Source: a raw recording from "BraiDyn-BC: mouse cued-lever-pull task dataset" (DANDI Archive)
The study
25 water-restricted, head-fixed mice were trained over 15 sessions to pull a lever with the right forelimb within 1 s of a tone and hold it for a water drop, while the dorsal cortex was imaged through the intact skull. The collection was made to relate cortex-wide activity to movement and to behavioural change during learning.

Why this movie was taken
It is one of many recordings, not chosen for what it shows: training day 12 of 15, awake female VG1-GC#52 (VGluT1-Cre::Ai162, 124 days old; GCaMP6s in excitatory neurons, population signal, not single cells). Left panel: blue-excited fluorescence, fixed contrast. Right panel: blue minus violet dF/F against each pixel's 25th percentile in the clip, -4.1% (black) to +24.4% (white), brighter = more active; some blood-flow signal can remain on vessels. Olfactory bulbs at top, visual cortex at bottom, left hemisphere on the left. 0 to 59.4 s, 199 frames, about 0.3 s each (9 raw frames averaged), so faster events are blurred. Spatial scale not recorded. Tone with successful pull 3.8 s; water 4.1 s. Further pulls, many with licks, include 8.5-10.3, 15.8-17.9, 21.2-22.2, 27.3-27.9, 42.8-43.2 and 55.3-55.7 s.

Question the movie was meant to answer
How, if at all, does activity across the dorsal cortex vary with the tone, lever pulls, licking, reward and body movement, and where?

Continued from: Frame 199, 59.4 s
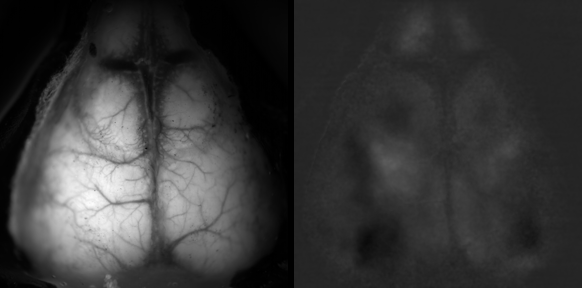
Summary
Dorsal cortex moves between a few recurring activity patterns as excitatory neurons in different areas fire together; GCaMP6s reports their pooled calcium, with slow decay. Strong broad states go with pulls, most of them with licks (4.5, 17.1, 22.2, 27.9, 43.5, 47.4, 51.0 and 55.8 s); a weaker one at 58.8 s has neither. They often sharpen into probable limb and trunk somatosensory cortex on both sides, usually with a stronger left lateral forelimb or orofacial focus, as expected if limb, face and posture feedback outlasts general arousal. Frontal cortex then usually falls early, leaving somatosensory and visual islands (29.1 s). Visual cortex may surge, sometimes on one side (left, 20.7 s; right, 51.9-52.2 s), or fall into compact troughs (49.5, 59.4 s). Between active states, a medial frontal and retrosplenial pattern recurs while limb cortex is low (25.5, 41.1, 45.9 s), and almost the whole cortex can fall quiet (34.8 s). The olfactory bulbs partly follow their own course. These shifts within about a second show regional drives added to a shared one.

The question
Partly answered. Body movement relates to limb cortex most clearly: over 2-s steps its activity follows the load sensor (r about 0.77; 0.65 without the rewarded period), with left lateral cortex similar. Pulls with lick contacts after 20 s raise limb cortex by 8-16 percentage points; momentary pulls without licks raise it by 8 or less, and the 51.9 s pull not at all. In the long pulls at 15.8 and 21.2 s the main rise comes with the first licks, not at pull onset. Licking, arousal or a longer pull may thus matter more than pulling itself, but licked pulls are also the longer ones, so these stay confounded. The left lateral focus, nearly twice the right at 4.5 s, fits right-forelimb drive, yet the response is largely bilateral. Tone, successful pull and reward fall within 0.3 s, about one averaged frame, and occur once, so their effects cannot be separated. The image stays still to within a tenth of a pixel, and the glow at the tissue edge follows the cortex, so motion does not explain the broad rises; residual blood flow may add to them.

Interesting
1. The two visual cortices usually rise and fall together (r 0.89), yet sometimes diverge: the left surges at 20.7 s, the right at 51.9-52.2 s, the left outlasts the right at 57.9 s, and compact troughs form at 49.5 and 59.4 s. At 25.2 s both surge with almost no body movement. Side-specific visual input or eye movement could explain this. I am confident of the pattern but less of its cause, since blood flow could deepen troughs. Pupil tracking, darkness and retinotopic mapping would test it.

2. The olfactory bulbs lag the cortex by about 0.3-0.6 s throughout, clearest at 47.1-48.0 and 50.7-51.6 s. Sniffing after movement or licking could drive them, or a slower local signal; confidence in sniffing is moderate. Recording breathing, faster frames and blocking the nostrils would test this.

3. Medial frontal and retrosplenial cortex are active together while limb cortex is low (25.5, 41.1, 45.9 s), mostly with little body movement and often within a second before a pull. Retrosplenial activity before pulls is no higher than expected by chance in this clip, whereas limb cortex is lower, so an internal state during stillness fits at least as well as preparation; confidence is low. Body video across many sessions, then silencing retrosplenial cortex, would test it.

